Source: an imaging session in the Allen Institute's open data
# Fidgets mark a doubling of gain in the visual cortex of a mouse that barely ran

Running is known to strengthen responses in the mouse's visual cortex. This mouse hardly ran. In 77 minutes of watching films she advanced about ten metres on her wheel, mostly in short shuffles. Yet the excitatory cells in the upper layers of her visual cortex followed those shuffles closely. Movements of less than a centimetre went with a sharp rise in activity, and the cells' responses to their favourite scenes were twice as large around a movement as in stillness. Even so, the population gave a good account of what was on the screen through all but one very long pause.

The same patch of cortex held a second surprise. About one cell in fifteen was unusually bright. These cells had a weak tendency to be active together, and in the last minutes they grew busier while their neighbours stayed quiet.

## The circuit and the experiment

Layer 2/3 of primary visual cortex receives visual signals largely through layer 4 and passes them to other cortical areas. Its excitatory cells also excite one another, are restrained by local inhibitory cells, and receive inputs that report the animal's state. In this mouse, a female aged 109 days, the calcium indicator GCaMP6f was expressed under the control of Cux2, a gene that marks excitatory cells of the upper layers. A cell brightens when it fires. The events described here are probably bursts, with many single spikes going unseen.

A two-photon microscope followed eight planes, 75 to 250 µm deep, in a column 400 µm wide, about 9.5 times a second. Of 558 cell-body outlines, 477 gave at least ten clear events. Many were the same neuron seen twice, which left 380 distinct cells. The session had no task or reward. The mouse saw 55 clips once each, 49 minutes in all. Midway through them, one 81-second film played 20 times in a row. The pictures themselves were not available, so the features that drove the cells are unknown.

A background signal that stepped abruptly with the film, almost certainly stray screen light, reached every plane. It confirmed the timing of each showing to about 50 ms, but it also made nearly silent outlines look responsive. All the numbers below describe cells with that background subtracted. A cell counts as "active" while its signal exceeds four times its noise level.

## 1. Reliable cells mark a second or two of film

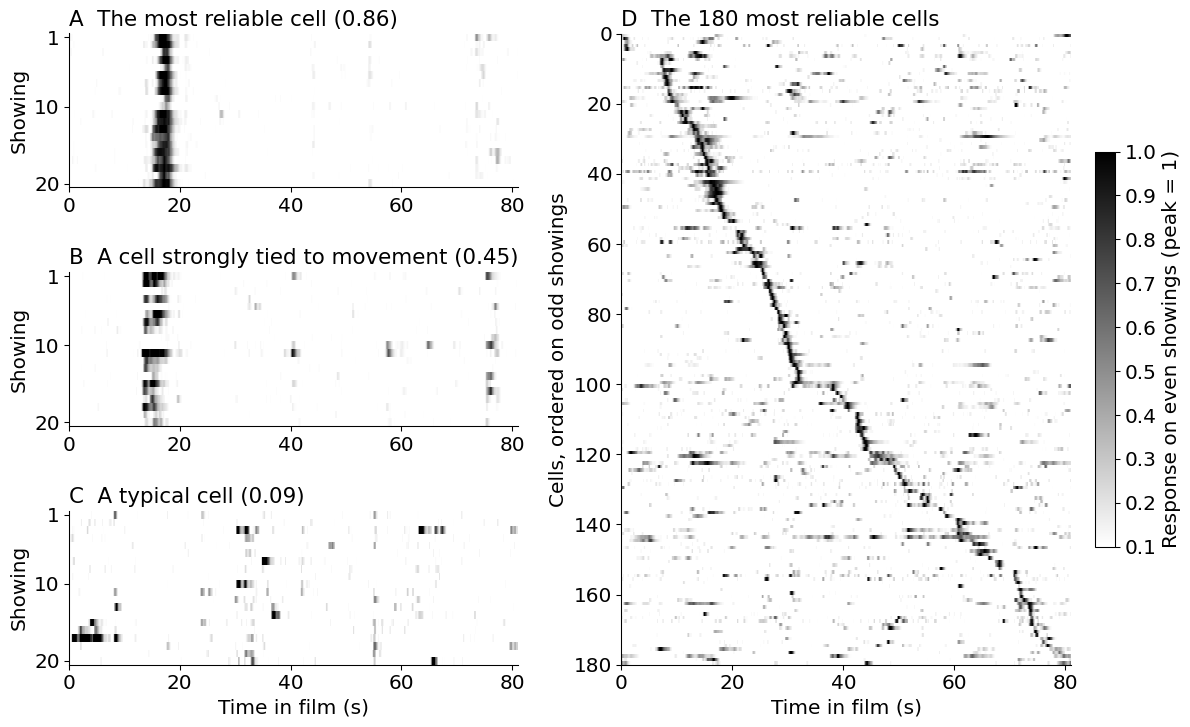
The circuit was sparse. About ten of the 380 cells were active at a typical instant, and never more than a tenth of them. The median cell produced 0.65 clear events a minute.

Most cells followed the repeated film better than chance (363, or about 330 if faint signals that could be leftover background are ignored), but they usually did so loosely. Reliability, the correlation between a cell's responses on two showings, had a median of 0.09. It is given in brackets for the three cells in panels A to C. The median cell was active at its best second on only 35% of showings. The 180 cells with reliability above 0.1 typically stayed above half their peak response for about 1.5 seconds of the 81, and together they covered most of the film (D).

The population was far more dependable than its members. One second of activity identified the position in the film, to within a second, 89% of the time on a held-out showing. Chance is 4%. Without the 53 most reliable cells, the rest still reached 79%.

Sixteen cells had reliabilities above 0.5. The best, at 0.86, lay 100 µm deep and fired from about the 16th to the 18th second on all 20 showings (A). In 49 minutes of other films it reached half that response only a handful of times.

Brief, well-timed episodes of variable strength are a known feature of these cells (Xia and colleagues, 2021). The probable cause is that only a close match between scene and receptive field lifts a cell past its inhibition and its firing threshold.

## 2. Movement goes with nearly twice the activity

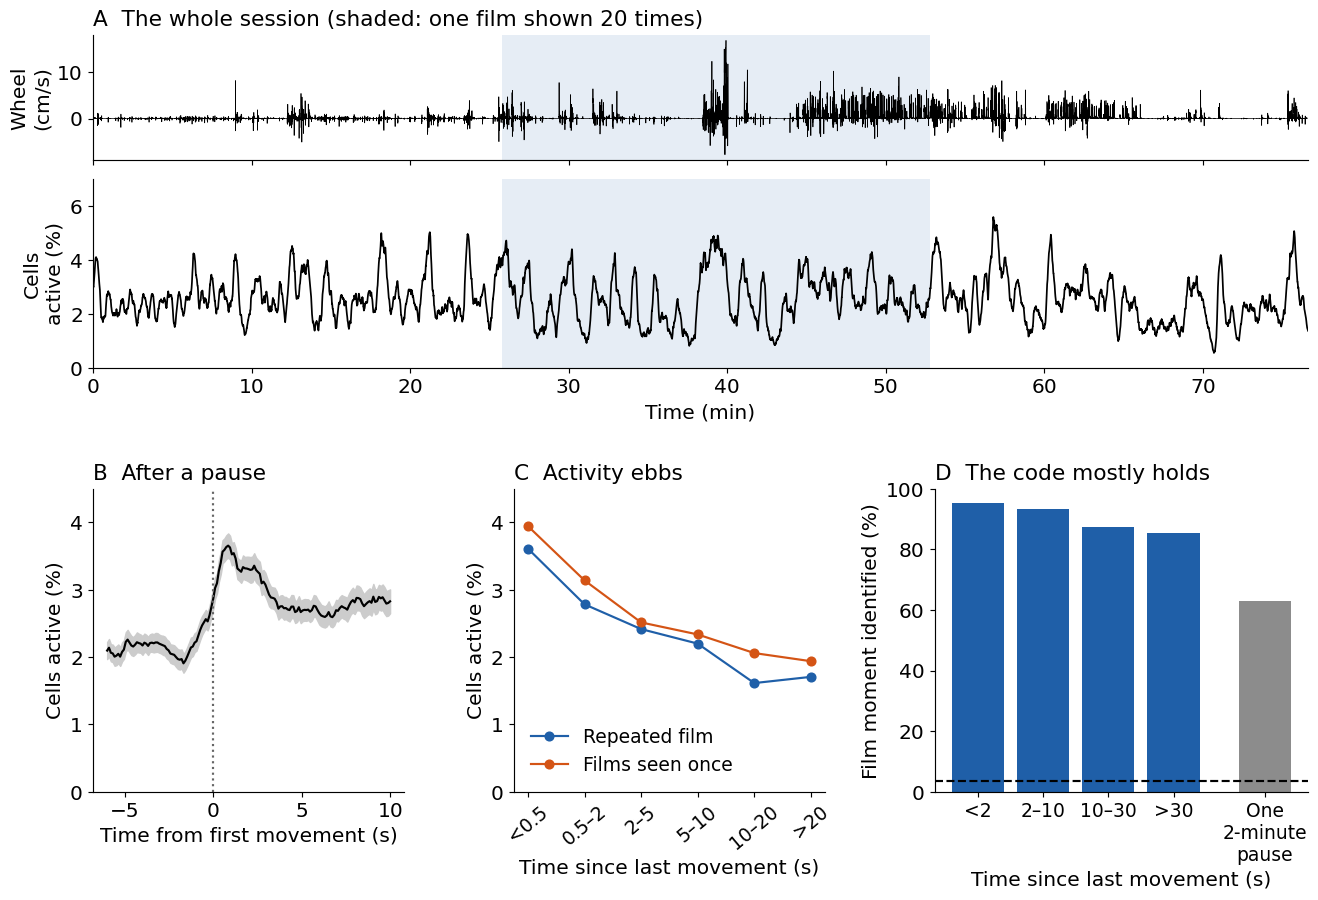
The wheel moved faster than 0.5 cm/s for 13% of the session, but sustained more than 5 cm/s for only 0.2% (A). During movement or within two seconds of it, 3.6% of cells were active. After more than ten seconds of stillness, 2.0% were. This 1.8-fold difference far exceeded the largest obtained by sliding the wheel record against the cells' activity, which was 1.2-fold. The effect ran almost entirely one way: 153 cells were significantly more active with movement and four were less active, where chance would give about ten of each.

Very little movement was needed. Bouts of less than a centimetre went with 1.6 times the activity of stillness, and bouts of more than ten centimetres with about twice. On 86 occasions the mouse stirred after a pause of at least ten seconds, moving the wheel a median of about 7 mm over the next three seconds. The active share rose from 2.1% to 3.5% (B), and it rose on 73 of those occasions. Even movements smaller than 5 mm came with a rise to 2.9%. Activity appeared to start climbing slightly before the wheel turned, and further movements often kept it up afterwards.

The raised activity also outlasted the last movement. From 3.9% while the wheel was moving, the active share fell to 2.6% two to five seconds later and settled at 2.0% after ten to twenty seconds. The decline was similar for the repeated film and the clips seen once (C). It is much slower than an ordinary calcium event, which is mostly over within a second.

Shaking of the brain is an unlikely explanation. The rise appeared in all eight planes and in every quarter of the session, and it survived subtraction of the glow immediately around each cell. Downward deflections, which shaking should also cause, became somewhat more common with movement. They remained 200 to 300 times rarer than upward ones.

The likeliest reading is that a fidget marks a brief arousal, which drives both the limbs and the cortex. No pupil measurements were available to confirm this. Eye movements that accompany a fidget could also contribute by shifting the image on the retina.

## 3. Around a movement, cells respond more to what they already prefer

Little of the extra activity came at arbitrary moments. Among the 180 more reliable cells, the average response at the preferred second was 11.8 times the noise level with recent movement and 5.3 times in stillness. Movements of under a centimetre went with nearly the same doubling. Responses to middling scenes grew by a similar factor, while in each cell's less preferred half of the film the two states differed by only a tenth of the noise level. The chance of responding at the preferred second fell from 68% to 49% in stillness. The state therefore acted like a gain, multiplying a visual drive that was already present, although added input passing through a firing threshold could look the same.

Cells differed in how much they needed it. The 16 most reliable responded on 98% of showings with recent movement and 94% without, although their responses also shrank by nearly half. At the other extreme was a cell 210 µm deep, shown in panel B of the first figure. It preferred almost the same stretch of film as the most reliable cell, but its response was more than ten times larger on seven showings with movement than on five still ones. A cell's dependence on movement carried over modestly from the repeated film to the other clips (rank correlation 0.37).

Halving the responses cost the population's message surprisingly little. The position in the film was identified 95% of the time near a movement, 87% after 10 to 30 still seconds, and 85% late in three longer pauses (panel D of the movement figure). The exception was a single pause of more than two minutes, spanning the ninth showing, when it fell to 63%. As many cells were active then as in the other long pauses, but they followed the film less faithfully. The mouse may have been drowsy or had her eyes partly closed.

Other work fits the change in gain. Running raises the activity of excitatory cells during visual stimulation but has little effect on them in darkness, probably because acetylcholine and noradrenaline change how strongly input is converted to firing (Pakan and colleagues, 2016). A reasonable guess is that the same systems were engaged here around much smaller movements. Cells driven far beyond threshold would respond in any state, while marginal cells would fail more often without this help.

## 4. Repetition changed little

Twenty showings did not obviously tire the circuit. The active share was 2.6% in the first five and 2.8% in the last five. Activity tracked how much of each showing the mouse spent in or just after movement (correlation 0.77). That share rose from 33% in the first five showings to 69% in the last five, so restlessness could have hidden some adaptation. The session cannot establish this. At equal movement, the estimated fall ranged from almost nothing to 30%, depending on how movement was measured, and still moments showed no fall.

The pattern of responses held. Successive showings correlated at 0.24 and showings at least 20 minutes apart at 0.20, a drift too small to separate clearly from chance. Patterns from the first five showings still identified 84% of moments in the last five.

Across the longer span of the clips seen once, individual cells did change. Seventy-three rose or fell steadily in event rate, against about three expected by chance, with 40 falling and 33 rising. One cell dropped from 7.4 events a minute in the first ten minutes to 1.3 in the last ten. Part of this is optical, because the focus drifted and about four in five of these cells changed in the same direction as their resting brightness. A third to a half of them, however, kept their brightness within roughly 20%. Slow shifts in excitability are plausible, but early and late clips differed, and none of this demonstrates learning.

## 5. Cells that like the same scene vary together, wherever they lie

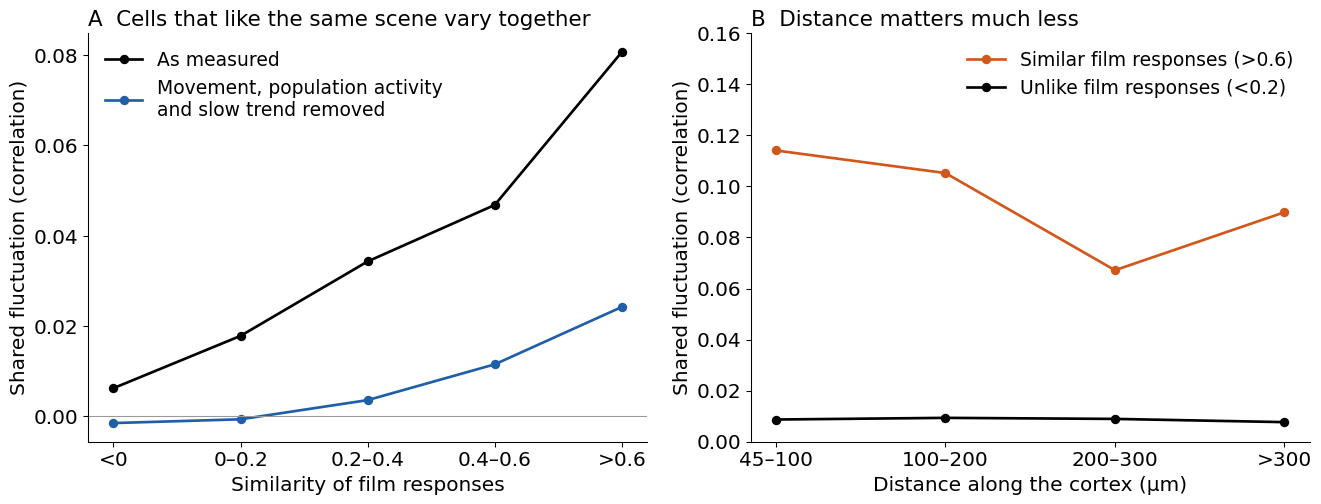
Two cells picked at random were nearly independent. Their departures from their average film responses correlated at 0.007, although subtracting the background may have removed some shared activity. Among the more reliable cells, pairs with similar film responses shared much more: 0.08, against 0.009 for dissimilar pairs, with similarity judged on separate showings (A).

These pairs formed loose groups around particular scenes. One 6.5-second stretch, 8% of the film, held the peaks of 34 of the 180 cells. A later five-second stretch held 24. Each group had strong and weak showings that followed the mouse's movement, with rank correlations of about 0.6 and 0.8.

Much of the sharing is therefore what a common gain would produce, since two cells can only be amplified together when both are being driven. Allowing for movement, overall population activity and slow trends reduced the correlation of similar pairs from 0.08 to 0.024. That remainder was small but specific, as dissimilar pairs fell to zero. The partnerships also extended to other pictures. During the clips seen once, similar pairs correlated at 0.047 and dissimilar pairs at 0.009.

Partners were not neighbours. They lay a median of 204 µm apart along the cortex, compared with 200 µm for reliable pairs in general. Their shared fluctuation was 0.11 at 45 to 100 µm and still 0.09 beyond 300 µm (B). Across all cells there was only a faint advantage for proximity, with correlations during the once-seen clips of about 0.01 or less even for near pairs. Pairs closer than 45 µm are left out here, because one neuron can masquerade as two.

Excitatory connections in this cortex are known to be sparse and to favour cells with similar responses, and some inhibitory connections follow the same rule (Znamenskiy and colleagues, 2024). Such interwoven subnetworks could supply the remainder. So could shared input from layer 4, or shifts of gaze that move a feature on and off several receptive fields at once.

## 6. A bright minority goes its own way

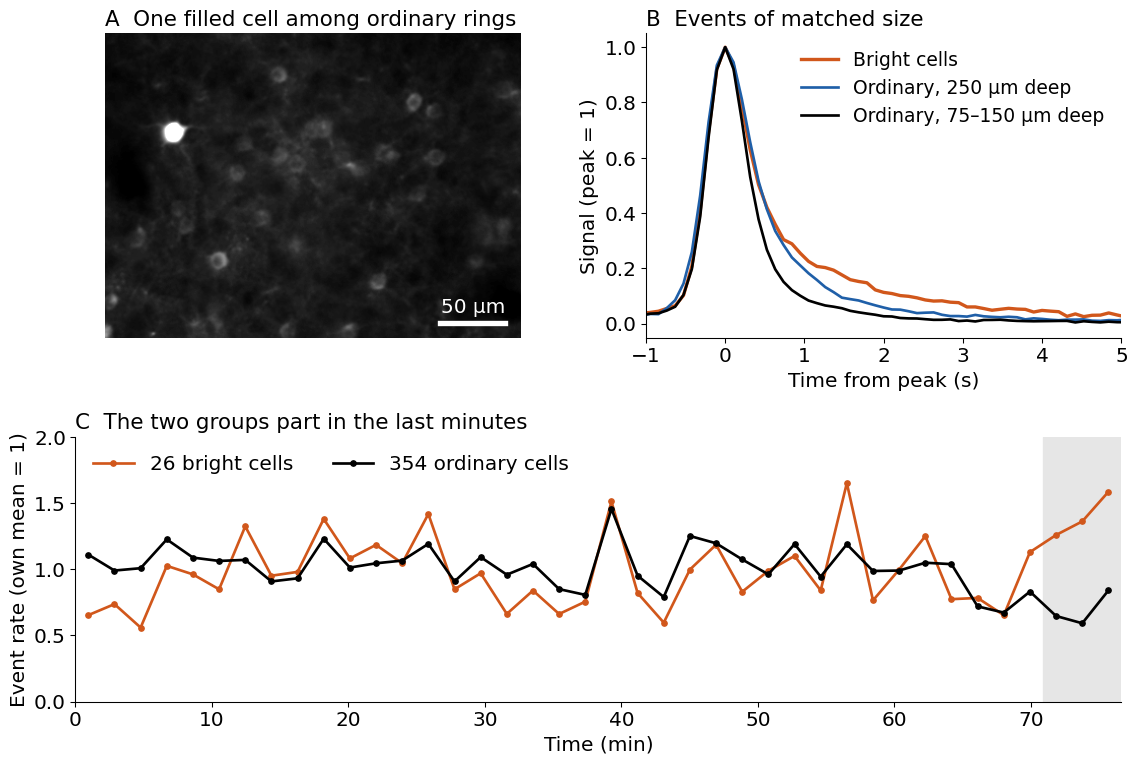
Most cells looked like dim rings, because the indicator normally stays out of the nucleus. Twenty-six, at the top of a continuous range, stood out from their surroundings about five times as strongly at rest, and most of these looked solidly filled (A). They appeared larger, 17 µm across against 14, and occurred in seven of the eight planes, most often the shallowest. Their events lingered. Two seconds after a peak, 11% of the signal remained, against 4% for events of similar size relative to noise in ordinary cells (B).

These cells were not blind. Their median reliability was 0.11, much like the rest. They made up 7% of the cells but supplied 23% of all active time, partly because bright, slow events are easy to see. The movement effect and the reading of the film were essentially unchanged without them.

They also had a weak tendency to fire together. During the once-seen clips, before the final minutes, their event counts correlated at 0.029. Ordinary cells with matched event rates gave 0.010, and none of 500 such groups reached the bright cells' value. The excess survived allowing for movement. During the repeated film, however, their shared fluctuations were no greater than overall population activity and state could explain. They may simply follow common input more closely than other cells do.

In the last six minutes the two groups parted (C). Bright cells rose from their earlier average of 2.1 events a minute to 3.0, and the 16 brightest doubled their rate. Ordinary cells gave 0.63, against their earlier 0.94. Their fall had come some minutes before, as the mouse settled, and was steepest in cells that had dimmed. Seventeen of the 26 bright cells increased, compared with 21% of ordinary cells. The gap was at least four times the largest in that direction in any earlier period of equal length. It persisted when only still moments were compared, and it spanned several clips.

Focus drift does not account for the rise, since it occurred both in bright cells that were dimming and in those that were brightening. The most striking cell went from 2.2 to 9.9 events a minute. It was visible in three planes and surged in all three, while growing brighter in the top one and dimmer in the bottom one.

The probable cause of the bright, slow appearance is an excess of indicator. In cultured neurons, GCaMP that accumulates in the nucleus goes with disturbed calcium channels and signalling (Yang and colleagues, 2018). One guess is that heavily loaded cells become more excitable after an hour under the laser. Another is that they are a natural subtype that expresses the indicator strongly and favoured the final clips or the mouse's state at the time. This was a single episode, noticed after the fact, and it cannot decide between them. Seizure-like events have been reported in one of seven mice of this genotype (Steinmetz and colleagues, 2017), but nothing here resembled a population-wide discharge.

## 7. The deepest cells have longer events

Depth made little difference to typical reliability or to dependence on movement (rank correlations of 0.06 and 0.10). The exceptional cells did lean shallow: 12 of the 16 most reliable lay at 150 µm or less, where 44% of the cells were found.

The clearer difference was in time course. Half a second after a peak, ordinary cells at 75 to 150 µm retained 27% of their signal, whereas those at 250 µm retained 41% (panel B above). The change was more a step than a gradient, since cells at 210 µm still resembled the shallowest, and it held among cells of equal brightness. The deepest cells might fire longer bursts or clear calcium more slowly. They might also hold more indicator, or need larger bursts to be seen through the overlying tissue, so this need not be a difference in spiking.

## What this mouse shows

In this one animal, the film largely determined which upper-layer cells fired at a given moment, and the strength of their responses followed her movements over the preceding ten seconds or so. A few cells reported their scene almost every time in any state. The rest responded more weakly and less often in stillness, yet together they usually kept track of the film. Counting only sustained running would have labelled almost this whole session as rest, and missed a twofold swing in the circuit's calcium response.

